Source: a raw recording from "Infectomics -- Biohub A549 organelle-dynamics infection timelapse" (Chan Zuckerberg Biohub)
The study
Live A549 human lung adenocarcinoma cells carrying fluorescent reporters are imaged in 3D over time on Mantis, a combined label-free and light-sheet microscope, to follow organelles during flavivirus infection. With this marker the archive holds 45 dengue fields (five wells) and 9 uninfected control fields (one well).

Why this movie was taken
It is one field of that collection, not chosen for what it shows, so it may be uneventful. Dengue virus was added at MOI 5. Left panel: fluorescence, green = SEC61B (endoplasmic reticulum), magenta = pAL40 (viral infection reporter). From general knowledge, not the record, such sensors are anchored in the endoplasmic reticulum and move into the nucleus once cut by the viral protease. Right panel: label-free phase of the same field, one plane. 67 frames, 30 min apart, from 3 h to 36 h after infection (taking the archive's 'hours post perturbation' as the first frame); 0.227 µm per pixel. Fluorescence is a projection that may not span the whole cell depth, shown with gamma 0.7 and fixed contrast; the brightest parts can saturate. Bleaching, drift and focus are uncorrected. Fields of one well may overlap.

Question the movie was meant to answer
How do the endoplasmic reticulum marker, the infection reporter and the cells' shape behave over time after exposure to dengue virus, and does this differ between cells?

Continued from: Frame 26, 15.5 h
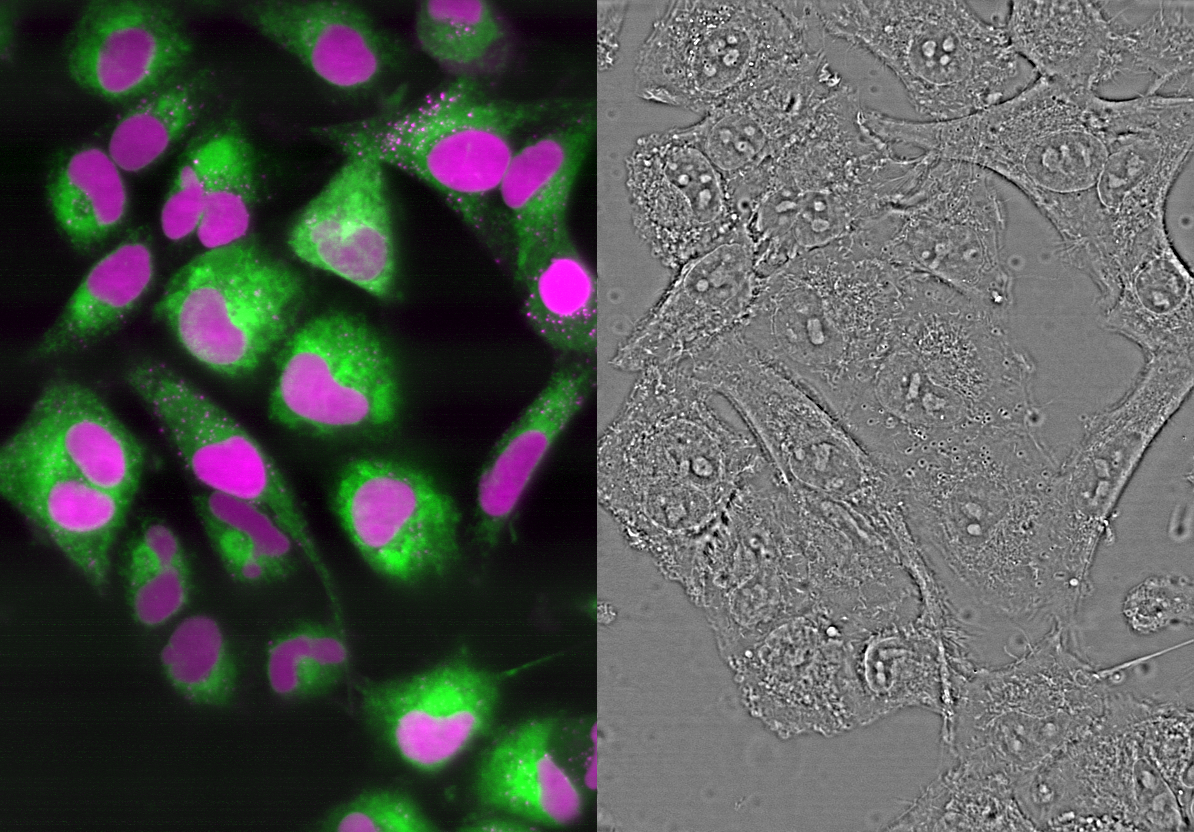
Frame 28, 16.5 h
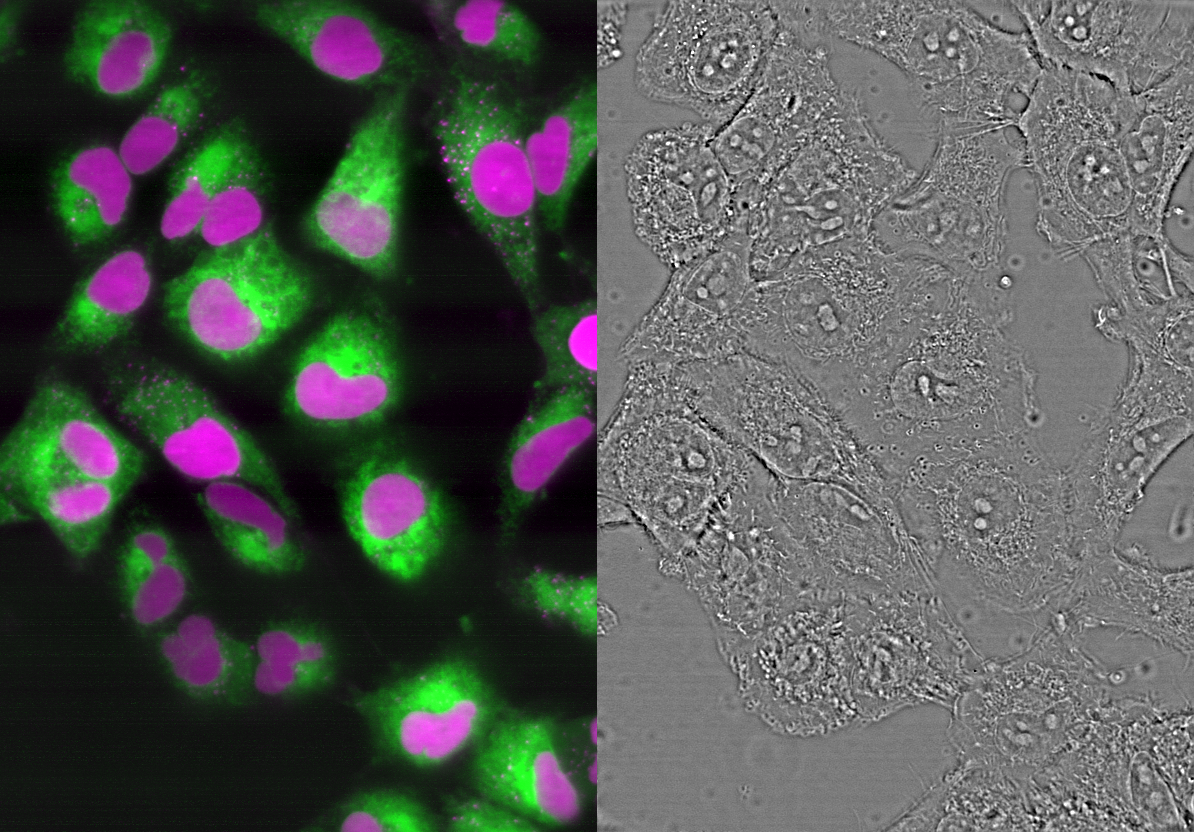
The lagging SEC61B-rich daughter is probably now crossing the protease threshold. Its cytoplasm loses diffuse pAL40 until SEC61B dominates there, while its nucleus brightens by about a third in the hour. The nucleus also unfolds from a deep notch to a nearly smooth outline as the cell stretches upward, so flattening no longer obscures the comparison in the way folding did. If this holds, it trails its sister by only about 1–1.5 h, and delay, rather than escape from infection, explains its earlier dimness.

Nuclear deformation still runs in both directions. The left sister's nucleus rounds further, whereas the undivided cell below packs SEC61B more densely into a deepening notch, and two nuclei in the lower group become more lobed. That mix again favours local mechanical pressure, although viral ER remodelling remains possible in the undivided cell.

Reporter-positive cells still retract and crawl: the spindle cell pulls in its long tail, and the upper-right cell withdraws its leftward process and reorients. No division or death is evident.

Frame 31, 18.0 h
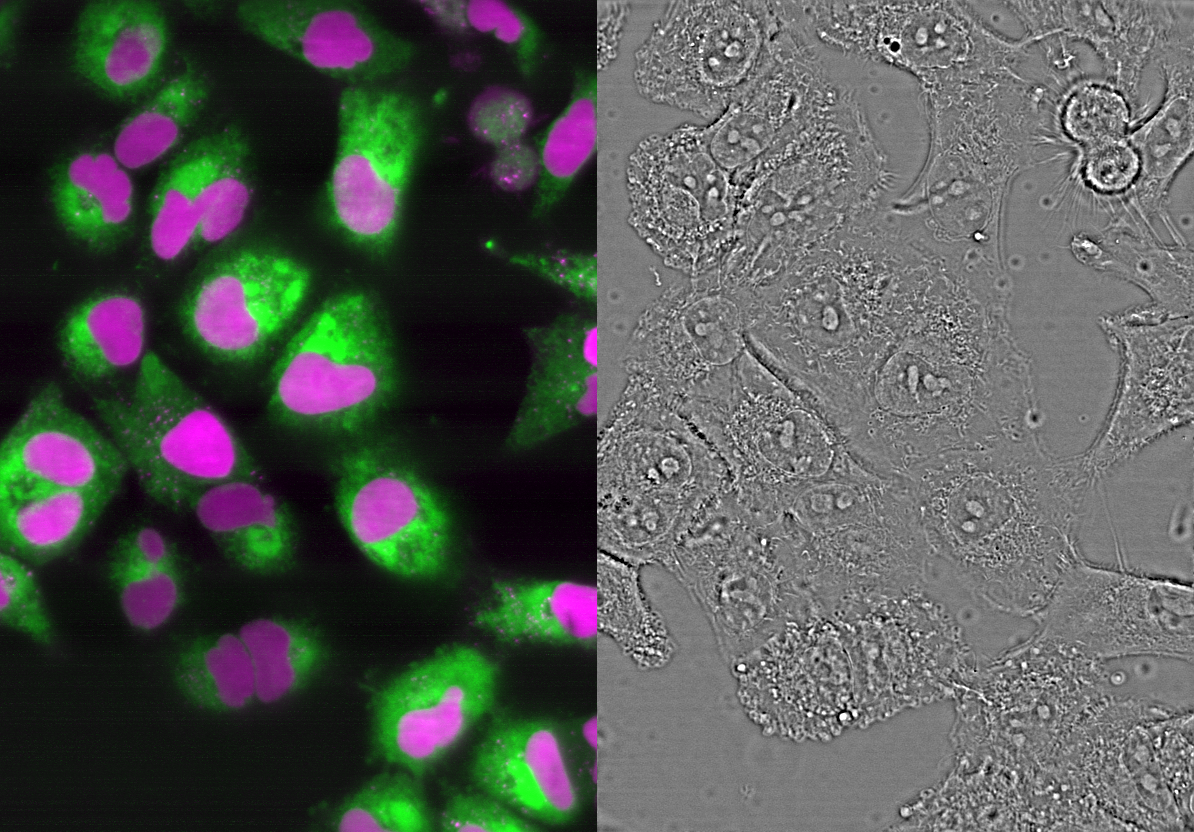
Reporter-positive cells are still dividing at 17–18 h. In the upper-right cell, pAL40 fills the nucleus at 17.0 h. By 17.5 h the cell has contracted, its reporter has spread through the cytoplasm, and SEC61B is excluded from two patches, probably the separating chromosome masses. Two rounded bodies of similar size sit on retraction fibres by 18.0 h, which fits cytokinesis better than death. Their pAL40 is diffuse and dim, so re-import is not yet visible; rounding out of the fluorescence depth may add to the dimness.

Some interphase ER is now becoming coarser. In the left SEC61B-rich daughter, dense clumps appear beside a nucleus that has become indented again, and the undivided cell below carries a similar, growing mass. This revives viral membrane remodelling as an explanation, though compaction by a centrosome–Golgi region remains possible. The lagging sister's nucleus holds its new pAL40 level while its cytoplasm loses more, supporting delayed cleavage.

In the lower group, one nucleus narrows to a small, almost separate lobe, and two cells draw together until their nuclei nearly touch.

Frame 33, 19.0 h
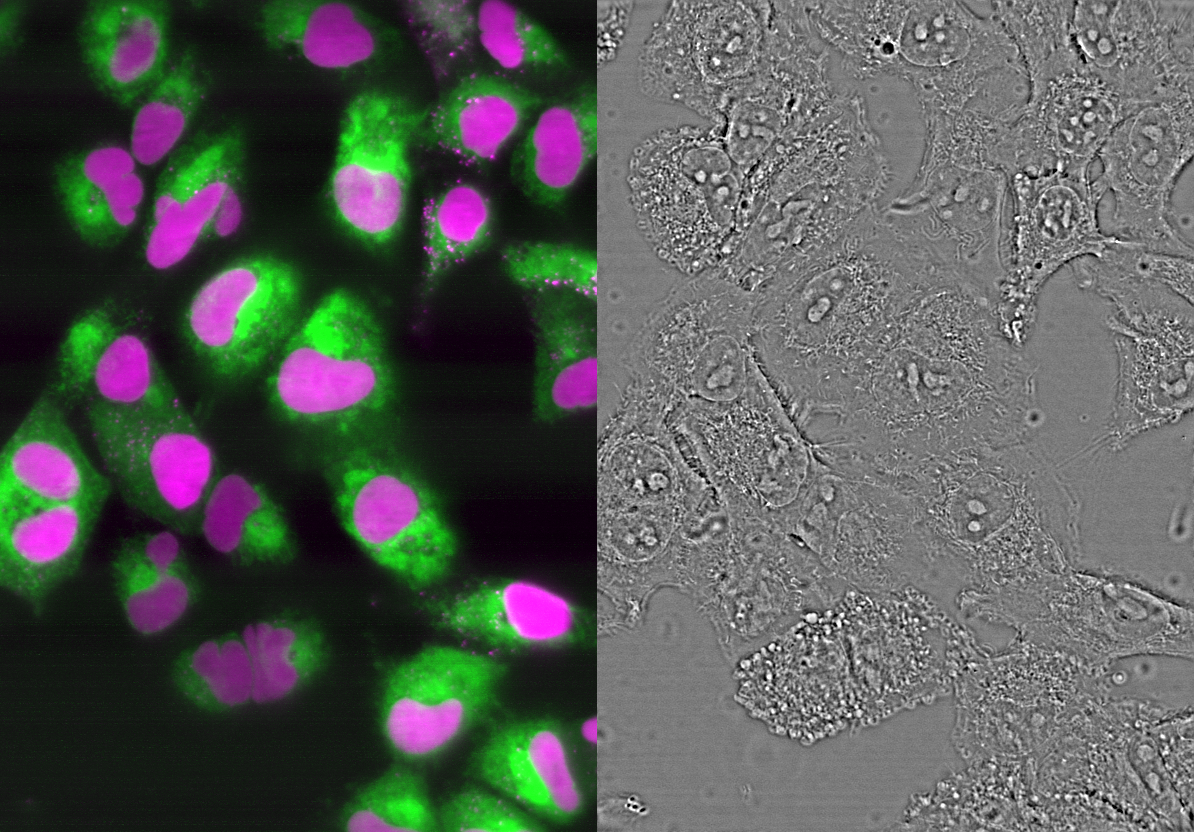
The two bodies that rounded at 18 h are living daughters that inherited the released reporter: by 18.5 h both have pAL40-filled nuclei, so nuclear import resumes within one frame of cytokinesis. By 19 h they have flattened and separated, the lower one drawing out a tail, with puncta scattered through their cytoplasm. Protease activity has therefore not blocked division or re-adhesion here.

In the left SEC61B-rich daughter, scattered ER clumps merge into a dense crescent pressed into the nuclear face. The lagging sister now gathers a similar band over a new nuclear dent, and the undivided cell keeps its mass. Three related or adjacent cells sharing this juxtanuclear ER makes replication-linked remodelling more plausible, but a centrosome–Golgi region or their high SEC61B expression could also produce it.

In the lower group, the close-set pair's nuclei wrinkle as phase shows coarser granules, possibly early stress or contraction; neither cell detaches. The nearly separate nuclear lobe noted at 18 h persists, whereas a beak-like lobe on the nucleus of the SEC61B-rich cell near the bottom retracts, so that deformation was reversible.

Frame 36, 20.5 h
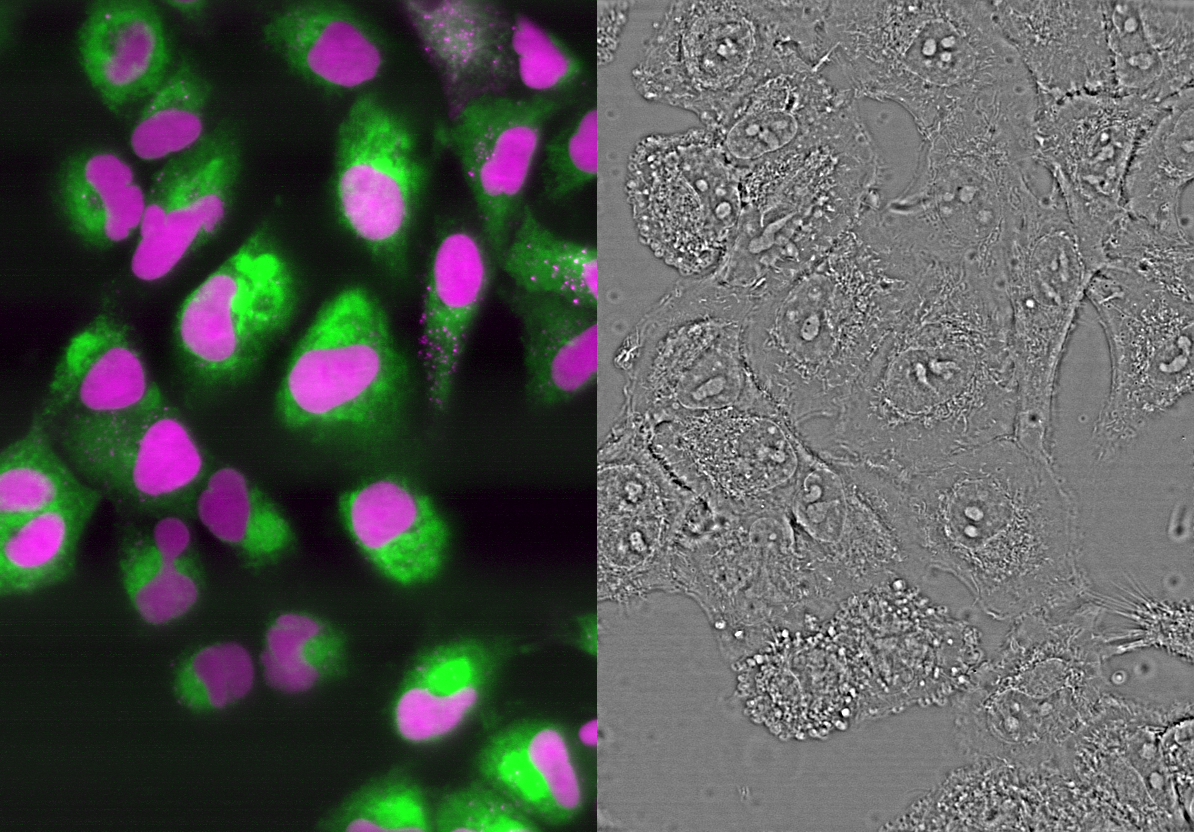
The ER masses beside the nuclei now diverge, so they look dynamic rather than like one steadily growing viral structure. In the left SEC61B-rich daughter, the crescent condenses into rounded, very SEC61B-rich lobes by 20.0–20.5 h, with looped ER around SEC61B-poor gaps as the nuclear notch opens. That could be viral membrane remodelling or stacked ER favoured by high SEC61B expression. In its lagging sister and the undivided cell, ER spreads out again and the nuclear dents relax, weakening the 19 h case for shared remodelling. A cell near the bottom does the reverse, compacting loose ER into a smooth mass against its indented nucleus.

The binucleate-looking cell forms a cavity free of SEC61B and pAL40 that dents one nucleus by 20.0 h, matching dark vacuoles in phase; its origin is unclear. The close-set pair's nuclei separate by 20.5 h, so their approach was reversible, though coarse granularity persists without detachment. In the left cell of the lower group, the small nuclear lobe stays joined by a thin neck.

The newest daughters spread, the lower trailing pAL40 puncta behind its nucleus. A bright-nucleus cell that had come in at the lower right contracts onto retraction fibres as it leaves view; its 20.0 h nuclear cleft cannot distinguish folding from early mitosis.

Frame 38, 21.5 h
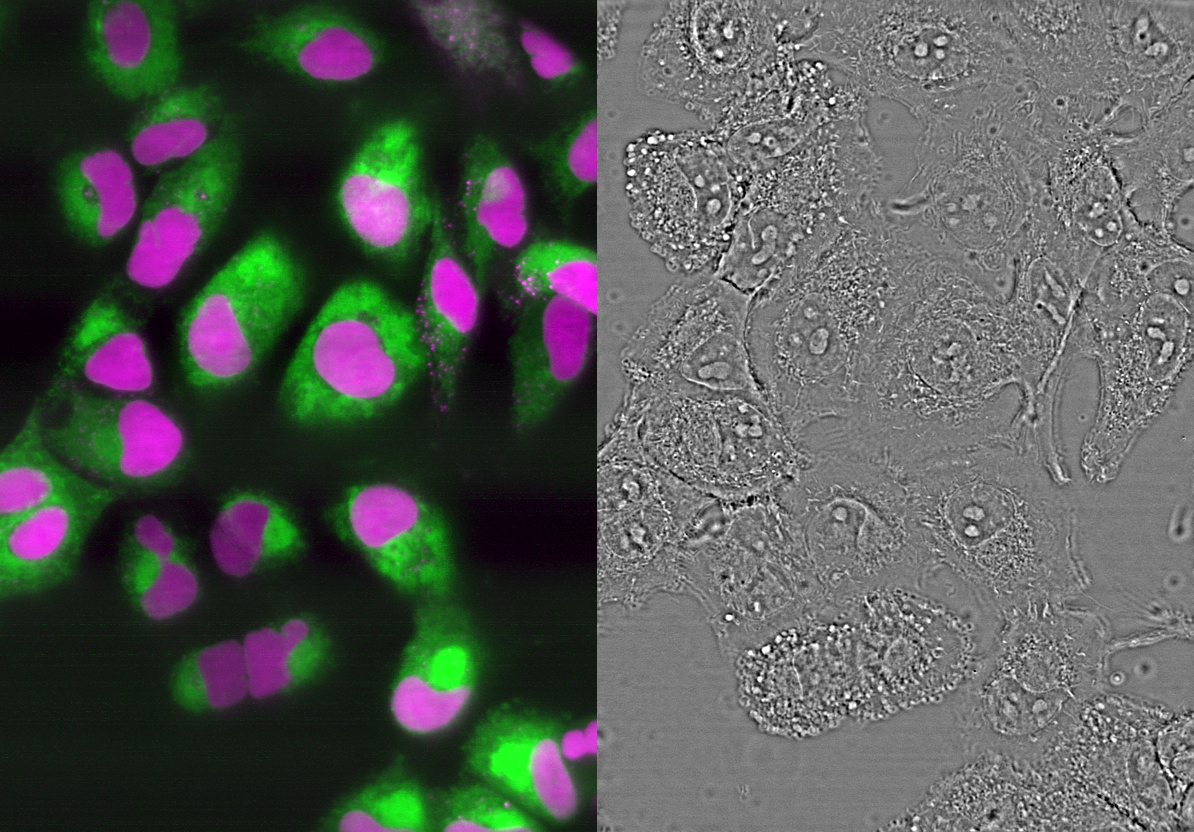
The dense ER beside nuclei now separates into a reversible and a persistent form. In the left SEC61B-rich daughter, the mass stays packed into a folded nuclear notch at 21.0 h, then disperses by 21.5 h, leaving an evenly filled cytoplasm and a smoother nucleus. Disassembly within about half an hour argues against a stable replication compartment; motor- or cytoskeleton-driven gathering of ER, or transient stacking, fits better. The undivided cell's nucleus also rounds as ER spreads around it. Near the bottom, however, one cell keeps a compact, smooth ER body against its indented nucleus, so viral remodelling or high-expression stacking remains possible there.

In the coarsely granular lower pair, the nuclei meet again and flatten face to face, with ER confined to their outer sides and one rounded outline in phase. This may be a binucleate cell, although tightly apposed neighbours remain possible. A granular cell at the left edge gathers larger refractile bodies, perhaps stress-related vacuoles or lipid droplets, but stays attached.

The upper-left cell is not a late switcher: its pAL40 has been mainly nuclear since about 10 h. Its nucleus now becomes a smoother oval as overlying ER clears, which only makes the existing load easier to see.

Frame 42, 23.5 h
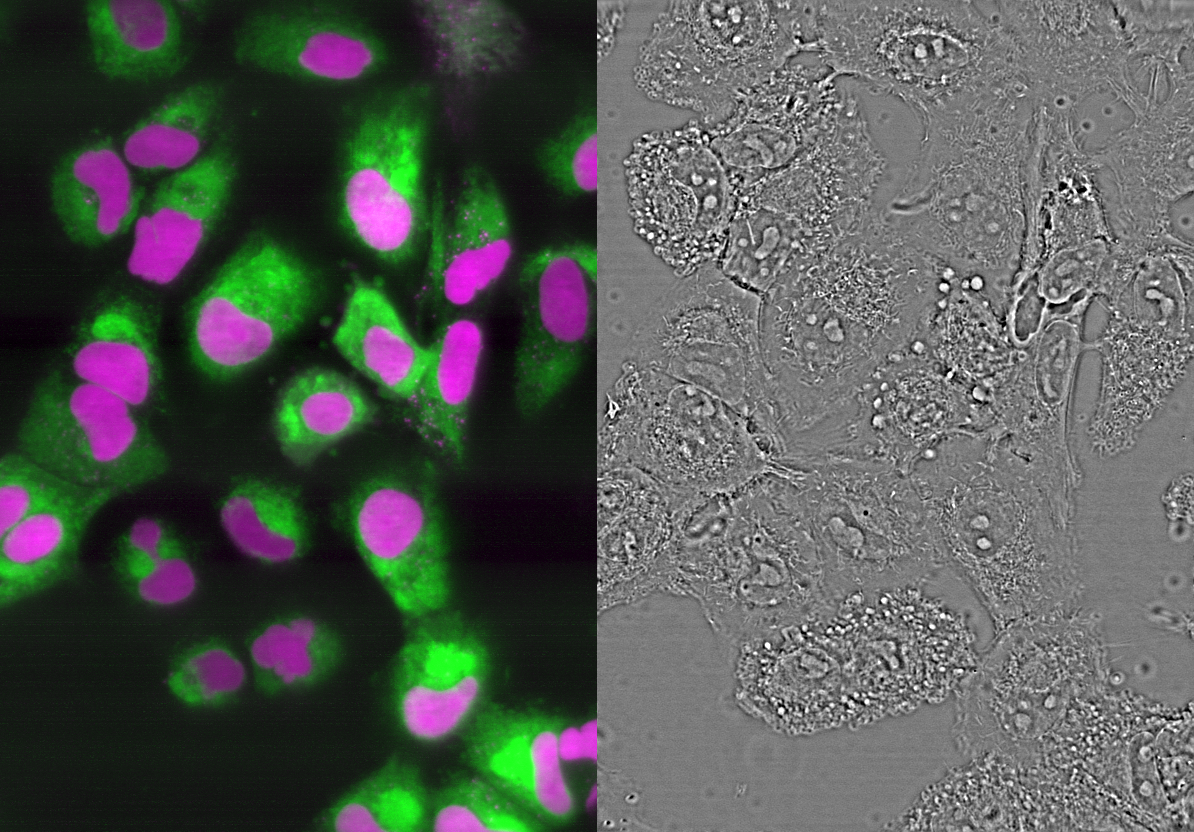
The undivided SEC61B-rich cell is now dividing while protease-positive. Its pAL40 leaves the nucleus at 22.0 h and fills the cell, even extending past the ER at one edge; this suggests soluble, cleaved reporter, unlike the membrane-anchored pool inferred in its dim neighbour's 9 h mitosis. By 22.5–23.0 h the cell rounds and its ER folds into loops and layers around an SEC61B-poor core, probably chromosomes and spindle. By 23.5 h two daughters have re-formed nuclei and already reloaded pAL40, with refractile blebs around them typical of late division. The ER dispersal and nuclear rounding I noted at 21.5 h may therefore have been preparation for mitosis rather than ordinary loss of an ER mass.

In the coarsely granular lower pair, the nuclei separate by 22.5 h, each with its own ER and a gap between them, making two apposed cells more likely than one binucleate cell. Both stay attached. Near the bottom, the dense ER masses persist beside indented nuclei.

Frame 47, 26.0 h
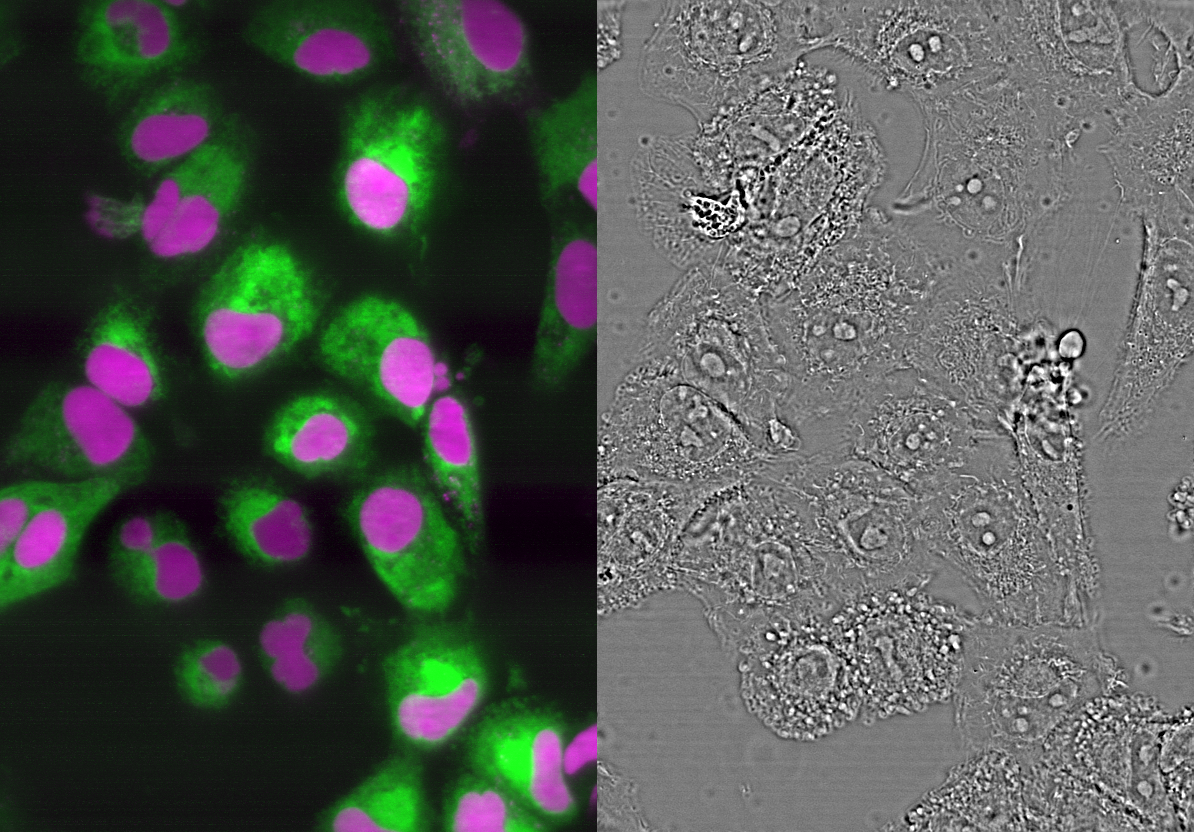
Death has probably begun among protease-positive cells, and it looks abrupt. The upper spindle cell of the right-hand pair, likely a daughter born at 18 h, still has a whole, pAL40-filled nucleus at 25.5 h. By 26.0 h only small pAL40-bearing blebs and a refractile, blistered cluster remain, which fits apoptotic fragmentation better than mitotic rounding. Its lower sister shortens but keeps an intact nucleus. In the same half hour the granular upper-left cell loses its nucleus and ER from their place, leaving fibrous fluorescent remnants and a dark, crumpled body in phase; collapse is likely, though detachment is possible. Both had held nuclear reporter for hours, so death lags protease activity; whether virus caused it is unproven.

Coarse granularity preceded only one collapse. The lower granular pair contracts around larger granules, and a cleft between them confirms two cells.

The daughters seen at 23.5 h stop blebbing by 24.0 h and flatten. The left SEC61B-rich cell's ER coarsens around gaps, most clearly at 24.5 h, without dying.

